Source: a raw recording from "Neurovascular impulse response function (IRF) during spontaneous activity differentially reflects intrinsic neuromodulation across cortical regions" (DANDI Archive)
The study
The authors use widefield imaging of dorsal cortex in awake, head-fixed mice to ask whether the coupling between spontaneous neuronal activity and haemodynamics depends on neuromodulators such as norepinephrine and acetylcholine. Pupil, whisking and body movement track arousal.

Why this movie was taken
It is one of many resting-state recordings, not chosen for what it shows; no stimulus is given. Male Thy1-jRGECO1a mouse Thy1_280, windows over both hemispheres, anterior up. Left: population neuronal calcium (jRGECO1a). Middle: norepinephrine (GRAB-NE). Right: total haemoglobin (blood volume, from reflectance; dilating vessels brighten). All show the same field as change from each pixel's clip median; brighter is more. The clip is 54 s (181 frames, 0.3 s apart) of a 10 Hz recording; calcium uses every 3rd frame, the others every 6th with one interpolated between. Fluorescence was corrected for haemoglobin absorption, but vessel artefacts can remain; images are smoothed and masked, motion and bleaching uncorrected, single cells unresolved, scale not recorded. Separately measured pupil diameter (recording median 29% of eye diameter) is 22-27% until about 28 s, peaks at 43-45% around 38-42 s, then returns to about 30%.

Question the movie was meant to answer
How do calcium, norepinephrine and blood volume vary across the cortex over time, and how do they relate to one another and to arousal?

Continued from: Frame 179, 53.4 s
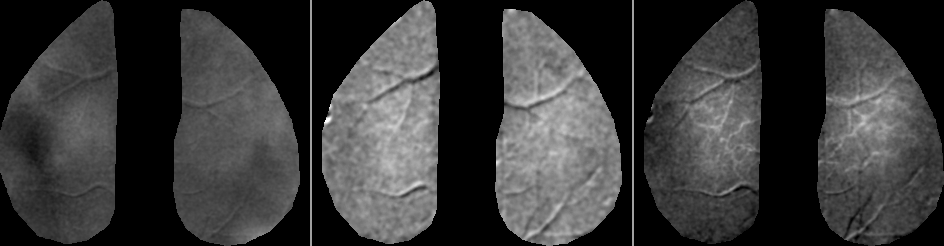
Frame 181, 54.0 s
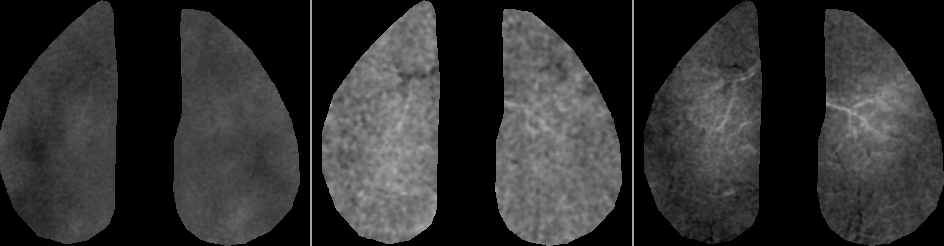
The neurons attempt one brief partial reactivation and then fall quiet, while the vascular response to the earlier surge starts to fade. At 53.7 s calcium recovers moderately across central cortex on both sides, with a left frontolateral focus, perhaps motor cortex, while left lateral neurons stay low. By 54.0 s all of this is gone. Such quick rebound and collapse, with the pupil near its median, again favours network switching over sustained drive, although the mouse is still moving.

Fine posterior and medial arterioles fade by 54.0 s, but the right frontocentral tissue stays partly full, as expected about a second after the anterolateral activity at 52.8 s. A right trunk joining the midline, with its branches, stands out again. It was already brighter than its surroundings at 46-50 s and at 52.8 s, and darker during the main arousal dilation, so it is more likely a draining vein than an arteriole newly dilating upstream. The rebound at 53.7 s is too recent to be the cause.

GRAB-NE eases slightly across both hemispheres as large-vessel edges vanish, so motion probably contributed to the 53.4 s rise. The right vessels remain bright in it, again suggesting haemoglobin overcorrection, so release remains unproven.

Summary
Cortical neurons, noradrenergic axons and blood vessels share this tissue, but they changed on different timescales. Throughout, neurons alternated between activation and quiet, often in mirrored areas of both hemispheres, as callosal, shared thalamic or movement-related drive would produce. At low arousal (0-28 s) they made brief patchy or broad activations, such as at 0.3, 6.9, 15.6 and 26.1 s, each followed within about a second by a small, diffuse blood-volume rise; around 18-20 s the hemispheres partly uncoupled. A bilateral activation peaked at 27.9 s, during a movement and as the pupil began to dilate, and fine arterioles brightened about a second later. After a brief activation at 32.1 s, strong activity ran from 34.5 to 40.8 s with a dip at 37.2 s, largest at 39.3-40.5 s around the pupil peak. Arterioles and central tissue filled most at 40.2-41.4 s, outlasting calcium, then recovered by about 43.8 s. Activations at 45.6 and 52.5 s, both with movement, were again followed by blood-volume rises, with the pupil returning to its median. GRAB-NE fluctuated at low arousal, climbed by about 3% from 34 s to a peak at 40.2 s with the pupil, and fell back by 42.6 s, with a second rise at 45.6 s.

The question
The movie answers partly. Calcium varies fastest and most regionally. Blood volume follows it by about 0.6-1.2 s in every arousal state and outlasts it: compare calcium at 18.6, 27.9, 39.3-40.5 and 52.5 s with vessels at 19.2, 28.8-29.4, 40.8 and 53.4 s. Local matching is weak but present at low arousal and strongest in the surge. Calcium and vascular responses were largest near peak pupil, but bilateral surges also occurred near its median, so arousal seems to scale rather than gate them. GRAB-NE and pupil rose and fell together across the clip, which fits reports that noradrenergic axons track pupil dilation (PMC5105162, PMC10238096). Its source is still unresolved: it also followed blood volume closely in space and time after 26 s, and in a control mouse a mutant sensor that should not detect norepinephrine rose with the pupil too. One arousal episode, with movement, calcium, blood volume and GRAB-NE rising together, cannot establish that coupling changes.

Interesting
1. Allowing for the lag, blood volume rose about 0.4 uM per 1% calcium at low arousal, 0.7 in the surge and 0.4 afterwards. Coupling may strengthen with arousal, or the vessels may respond more than proportionally to long, strong activity. Confidence is low to moderate. Matching calcium events by amplitude and duration across pupil states, then blocking adrenergic receptors locally, would test this.

2. At the pupil peak GRAB-NE rose by over 2% in frontal cortex, where blood volume rose least, and by over 3% centrally, where it rose most. A diffuse component, perhaps norepinephrine, may add to a haemoglobin-linked one. Confidence is moderate in the pattern, low in the cause. Matching dilation events in many mutant-sensor recordings, or silencing the locus coeruleus, would separate them.

3. Large trunks joining the midline were darker than surrounding tissue at 36.6-39.0 s, while arterioles dilated, and brighter from 42 s. They are probably draining veins, which lose blood early in locomotion in other mice (PMC11931294) and may refill later. Confidence is low, because small brain shifts also change their contrast. Separating arteries from veins by oxygenation, with motion correction, would test this.

